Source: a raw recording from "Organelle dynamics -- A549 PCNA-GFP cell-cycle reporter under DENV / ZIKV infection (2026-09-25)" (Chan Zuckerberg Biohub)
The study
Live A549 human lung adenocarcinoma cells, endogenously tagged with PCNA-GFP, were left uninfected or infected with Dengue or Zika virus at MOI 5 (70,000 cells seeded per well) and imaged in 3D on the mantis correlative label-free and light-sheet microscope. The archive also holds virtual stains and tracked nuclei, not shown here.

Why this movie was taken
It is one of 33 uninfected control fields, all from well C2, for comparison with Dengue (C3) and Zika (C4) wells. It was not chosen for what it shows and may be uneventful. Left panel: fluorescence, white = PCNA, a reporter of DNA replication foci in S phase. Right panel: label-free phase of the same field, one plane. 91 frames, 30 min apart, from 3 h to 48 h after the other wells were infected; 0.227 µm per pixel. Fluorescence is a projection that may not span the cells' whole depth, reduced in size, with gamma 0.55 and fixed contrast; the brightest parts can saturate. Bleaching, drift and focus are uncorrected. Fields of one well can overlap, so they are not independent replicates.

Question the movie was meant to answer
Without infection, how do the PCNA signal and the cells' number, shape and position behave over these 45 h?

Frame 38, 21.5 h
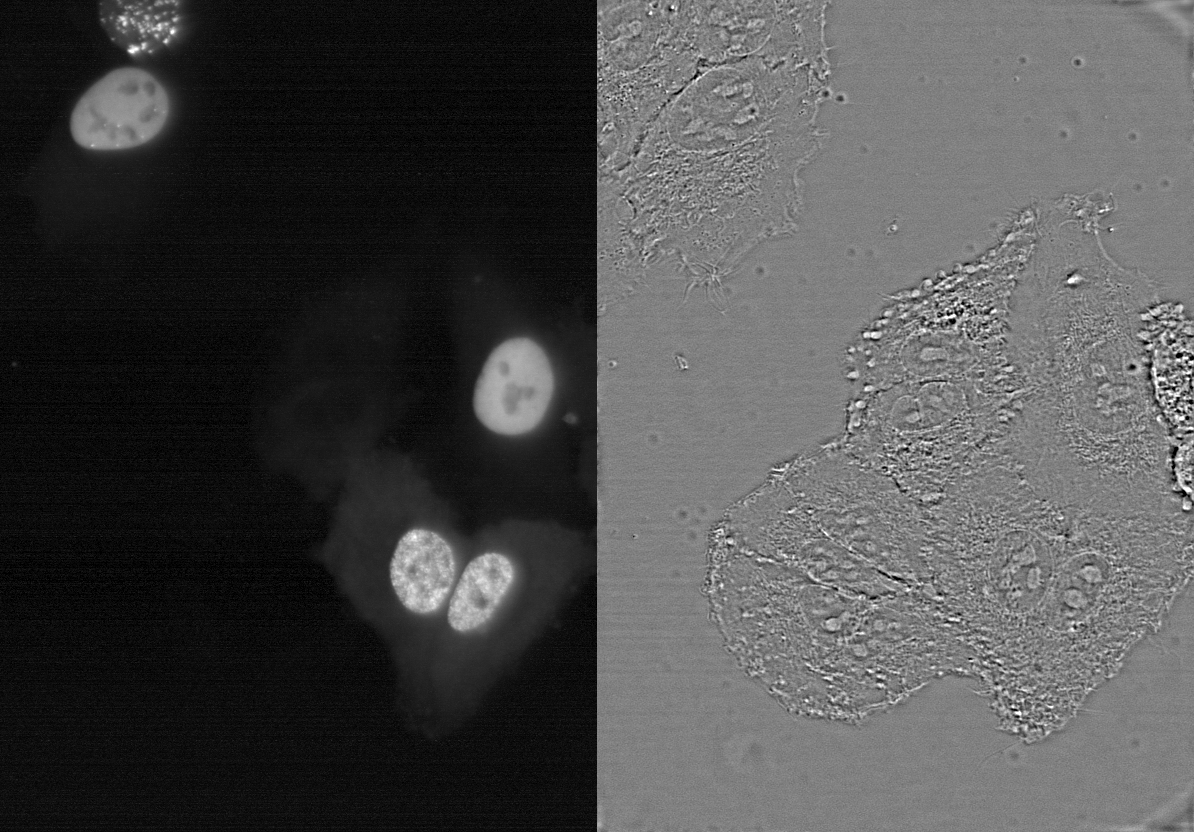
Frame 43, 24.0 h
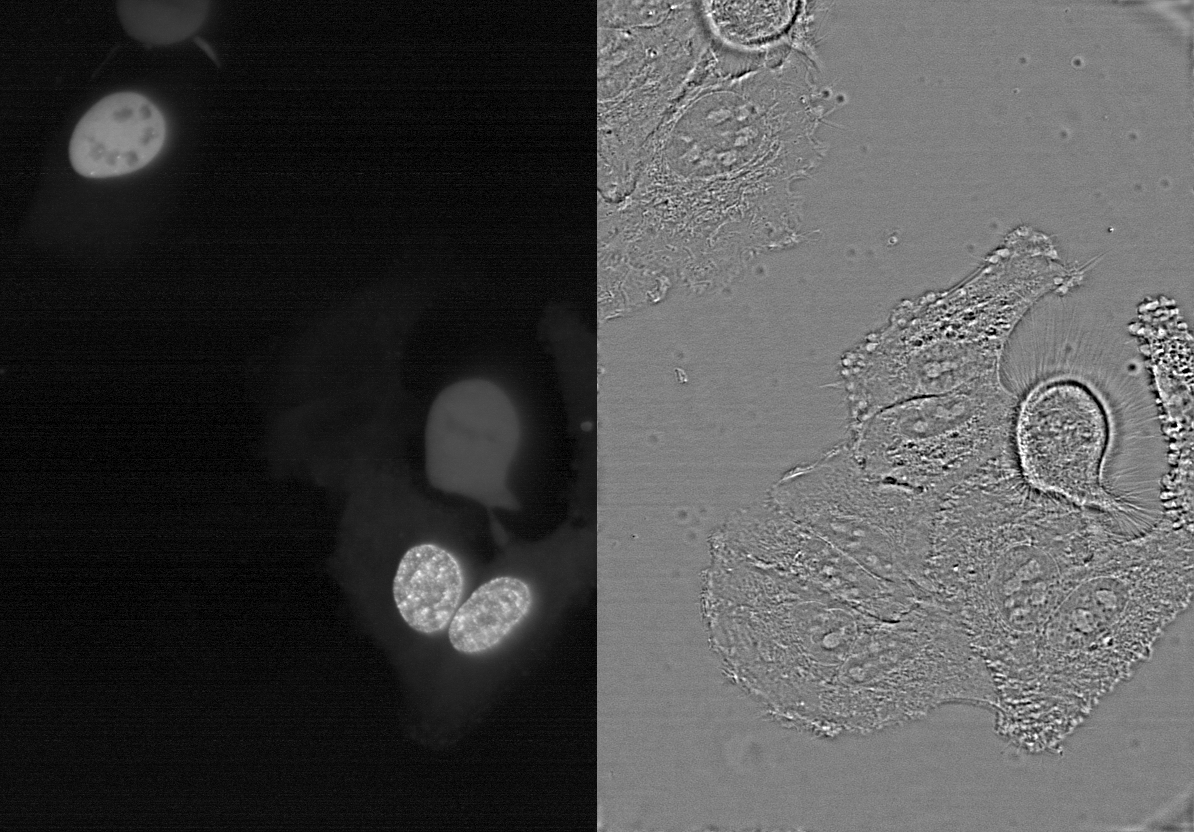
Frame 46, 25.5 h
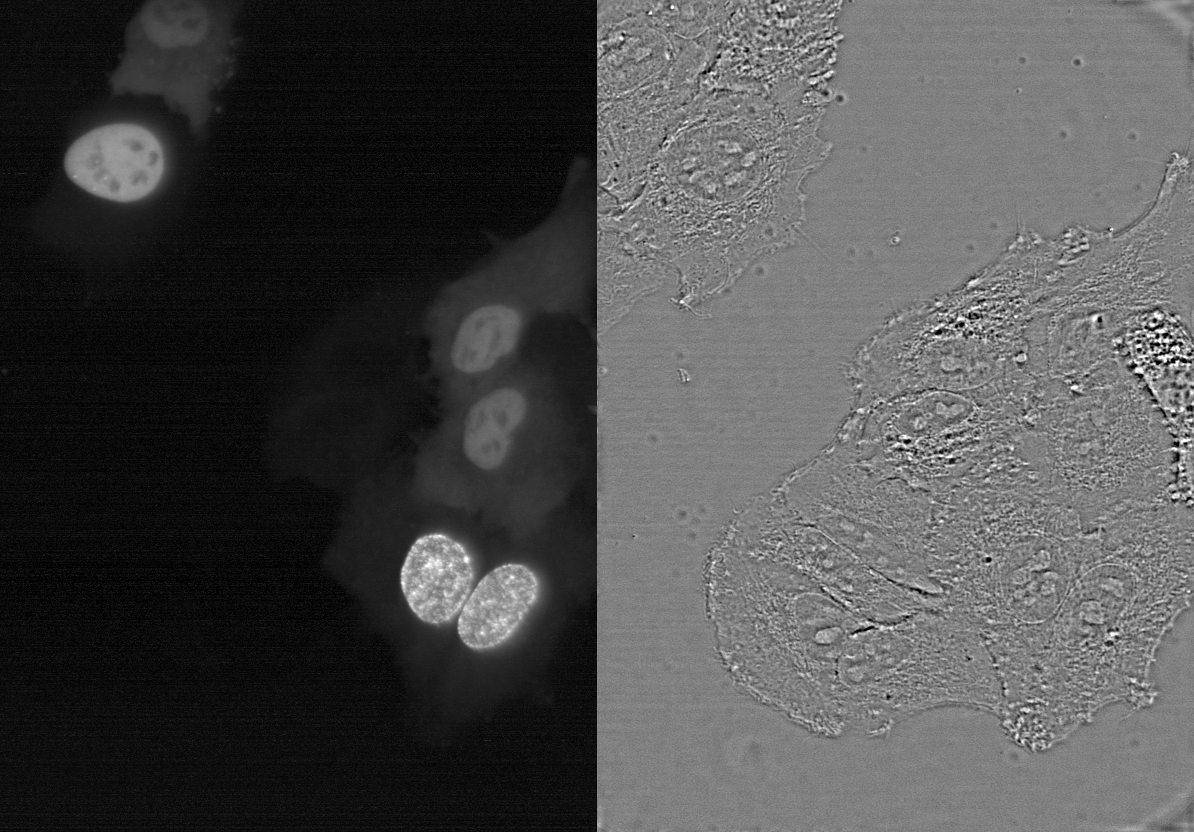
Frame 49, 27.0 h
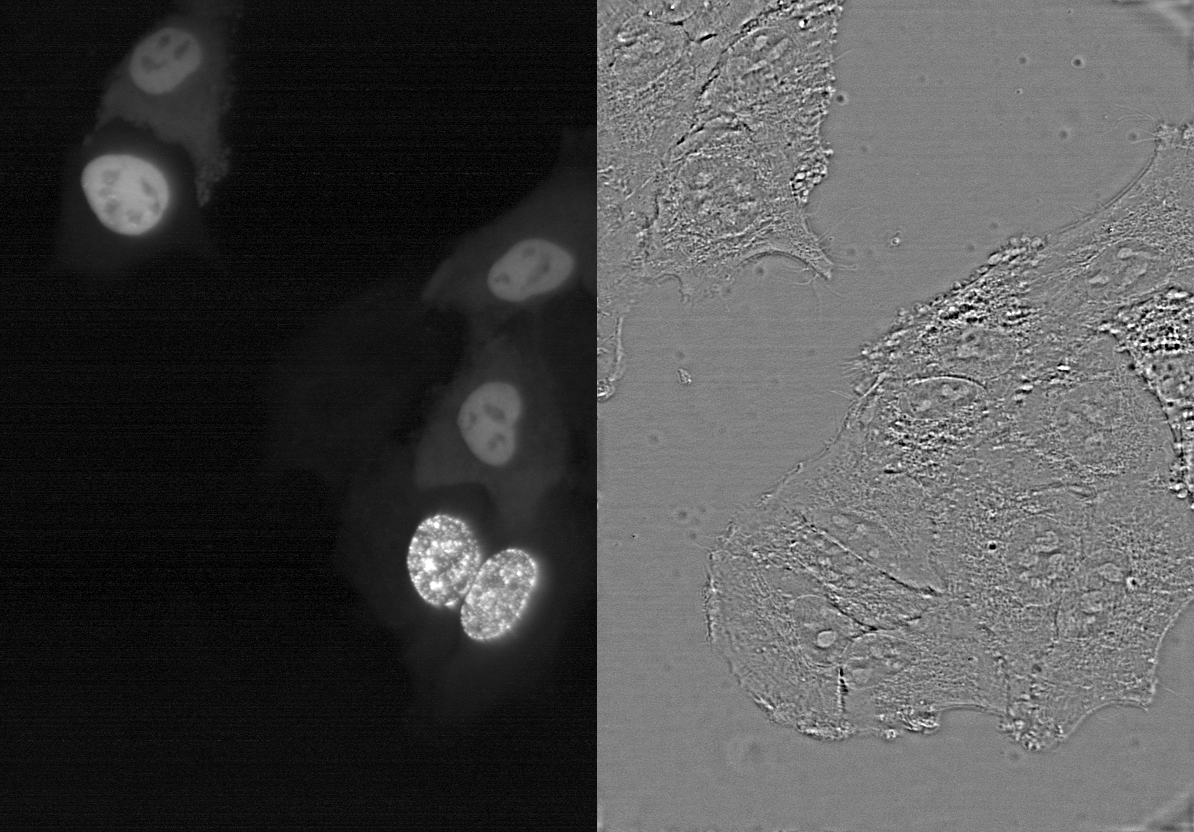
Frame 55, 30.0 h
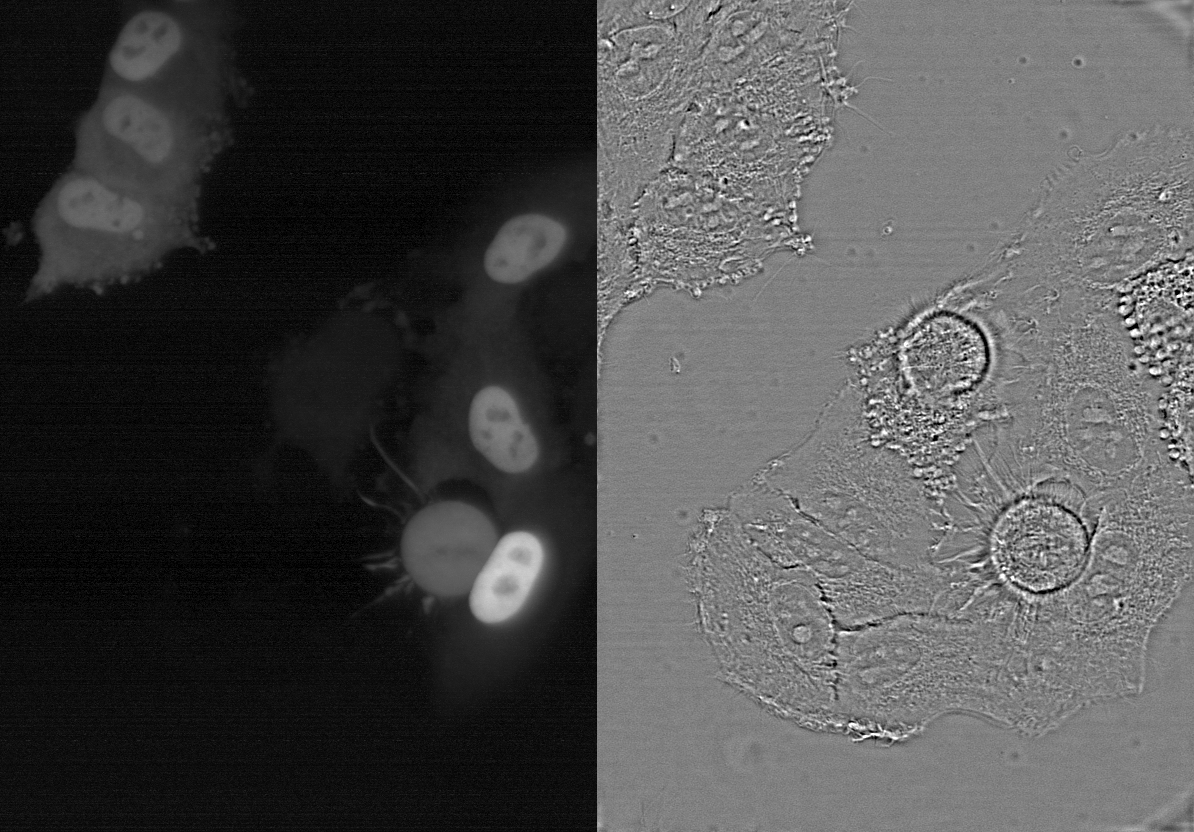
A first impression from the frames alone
Delayed G2 with lingering PCNA foci precedes probable micronuclei and a 20 h non-replicating state. Frames: after S phase collapses at 20.5 h, a handful of tiny PCNA foci persist for about 6.5 h, until just before mitosis. One daughter then has a lobed nucleus with two small PCNA-positive bodies beside it, and neither daughter forms foci by 48 h. Known: under-replicated or damaged DNA can delay G2, mis-segregate into micronuclei and raise p21 in daughters. Inference: this may be one continuous chain from unfinished replication to daughter quiescence, caught without virus or drug. It is one lineage, and a neighbour with a short G2 in its mother also stays smooth.

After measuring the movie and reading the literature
A few replication dots linger until cell division
In one uninfected lung-cancer cell a few dots of a DNA-replication protein stayed in place for 6 to 7 hours after DNA copying ended, almost until it divided; one daughter then had two small nucleus-like bodies and neither daughter began copying DNA in the 20 hours left, but other cells show each later event without long-lasting dots.

What cannot be tested here comes first: whether the dots are DNA synthesis, whether the small bodies hold DNA, and whether the daughters carry damage or p21. The test that could be run, whether the outcomes need long-lived dots, went against the proposed chain.

One uninfected cell in the upper-left finishes S phase between 20.0 and 20.5 h. Six small PCNA spots remain, falling to three or four, and are visible until about 26 h, marginally to 27 h; it rounds at 27.5 h. They keep their places in the nucleus for ten frames. Persistence is 6-7 h at five thresholds and 2.5 h at the strictest.

This is 1 of 28 ends of S phase in five movies with foci for 4 h or more. Most other nuclei reached mitosis in under 3 h and could not have scored so high. Among six with a smooth gap of at least 4.5 h, two kept foci for 3.5 h or more, this one and a nucleus in field 0115; four did not. So lingering foci recur in a weaker form, and a long G2 does not need them.

After division one of two daughters has two round bodies beside a lobed nucleus, to 48 h. They hold more PCNA than cytoplasm and less than nucleus, as micronuclei should, but a lobe joined out of plane would look alike in projection. Neither daughter shows S-phase foci in 42 frames; the film's end cuts off the wait.

The chain from unfinished replication through mis-segregation to quiescence is weak. The sister without bodies is smooth too, as is a neighbour from another mother. Elsewhere a mother with foci for half an hour gave a daughter smooth for 29 h, two mothers each gave one replicating and one smooth daughter, and a daughter with a small extra body was in S phase about 9.5 h after its mother rounded. PCNA in the lower smooth daughter rises slowly, which fits a long G1.

No paper accompanies the data. The nearest I opened, PMC5364389, shows natural S-phase damage passing p21 from mother to daughter; p21-dependent quiescence occurs spontaneously in TP53 wild-type lung cancer lines (PMC11876327); and synthesis continues in G2 under mild stress (PMC9226383). What is left is the direct view of fixed G2 foci in one lineage. I give about 80% to PCNA retained at a few sites in a slow G2, 85% to micronuclei, and 10% to one cause joining all three. It suits a population test with the archive's tracked nuclei.

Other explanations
1. Coincidence: lingering foci, a common segregation error in a cancer line, and ordinary long-G1 daughters. ~55% for the daughter part. For: (a)-(f). Against: all fall in 1 lineage.

2. Shared upstream cause (light dose, crowding, damage, p21) for the long G2 and the smooth daughters. ~30%. For: the unrelated neighbour in the same island is also smooth. Against: its mother's G2 was short.

3. Late PCNA unloading or repair rather than unfinished replication. ~45% for the foci; PCNA marks a loaded clamp, not synthesis, and no test here separates them.

4. Detector, noise, projection or focus artefact for the foci. <3%: fixed sites over ten frames, four of five main thresholds agree. Projection can hide faint foci in other nuclei, so it could exaggerate rarity, not create these dots.

5. Bodies are vesicles, blebs or out-of-plane lobes of the nucleus. ~15%. The projection could make a lobe joined above or below look separate.

6. 'Quiescence' is a long G1. Likely for at least the lower daughter: its nuclear PCNA climbs from 38 to 56, whereas tagged PCNA is lost on exit in PMC5464964.

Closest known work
Nearest opened: PMC5364389 (passages). Tagged PCNA and p21 in untreated live human cells; natural S-phase damage raises p21 in mother G2 and daughter G1 and sets arrest. Same: the mother-to-daughter logic without drug. Differs: no residual G2 foci or micronuclei in the passages read. It found no direct correlation of mother G2 with daughter G1 length, which it suggests is masked by noise in mitotic timing. Left as new: only the direct view of fixed G2 PCNA foci for 6-7 h, followed to the daughters, in 1 lineage.

PMC11876327 (opened, passages): A549 mRuby-PCNA among other lung lines; spontaneous p21-dependent quiescence linked to 53BP1 bodies in TP53 wild-type lines. Makes smooth daughters ordinary; no residual foci in passages read.

PMC9226383 (opened, passages): under mild replication stress, synthesis continues through G2 and releases an ATR block to mitosis. Differs: aphidicolin and EdU.

PMC5464964 (opened, passages): tagged PCNA is uniform in G2 and lost on cell-cycle exit.

PMC8035210 (opened, passages): multinucleation, unlike other nuclear atypia, blocks proliferation in p53-compromised cells; not directly transferable to A549.

Abstracts only: PMC4488665, PMC5751214 (replication stress, mitosis and G1 traces); PMC7502055, PMC9968706 (fate of drug-induced micronucleated HeLa cells); PMC4956615 (retained PCNA in yeast).

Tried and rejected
Went against or limited my reading: at 8 MAD the persistence drops to 2.5 h; at the absolute cut texture in bright nuclei counts as foci; with circular masks other5 track 11 falls from 3.5 to 0.5 h because its long nucleus is clipped, though the dots are plain by eye, and other4 track 6 rises to 5.0 h through a touching S-phase nucleus (refuted by eye). The 28 S-ends include nuclei at the edge and without a later division, and most gaps are too short to allow 7 h.
Rejected: noise; rim or nucleolar preference; saturation; repeated frames; bodies already in the mother (none seen in frames 36-49). Areas of touching daughters unreliable, not used.
Side observation, not pursued: in other3 one nucleus is smooth from about frame 24 to 35, then shows S-phase foci at frame 36 with no mitosis between, fitting a second S phase without division.

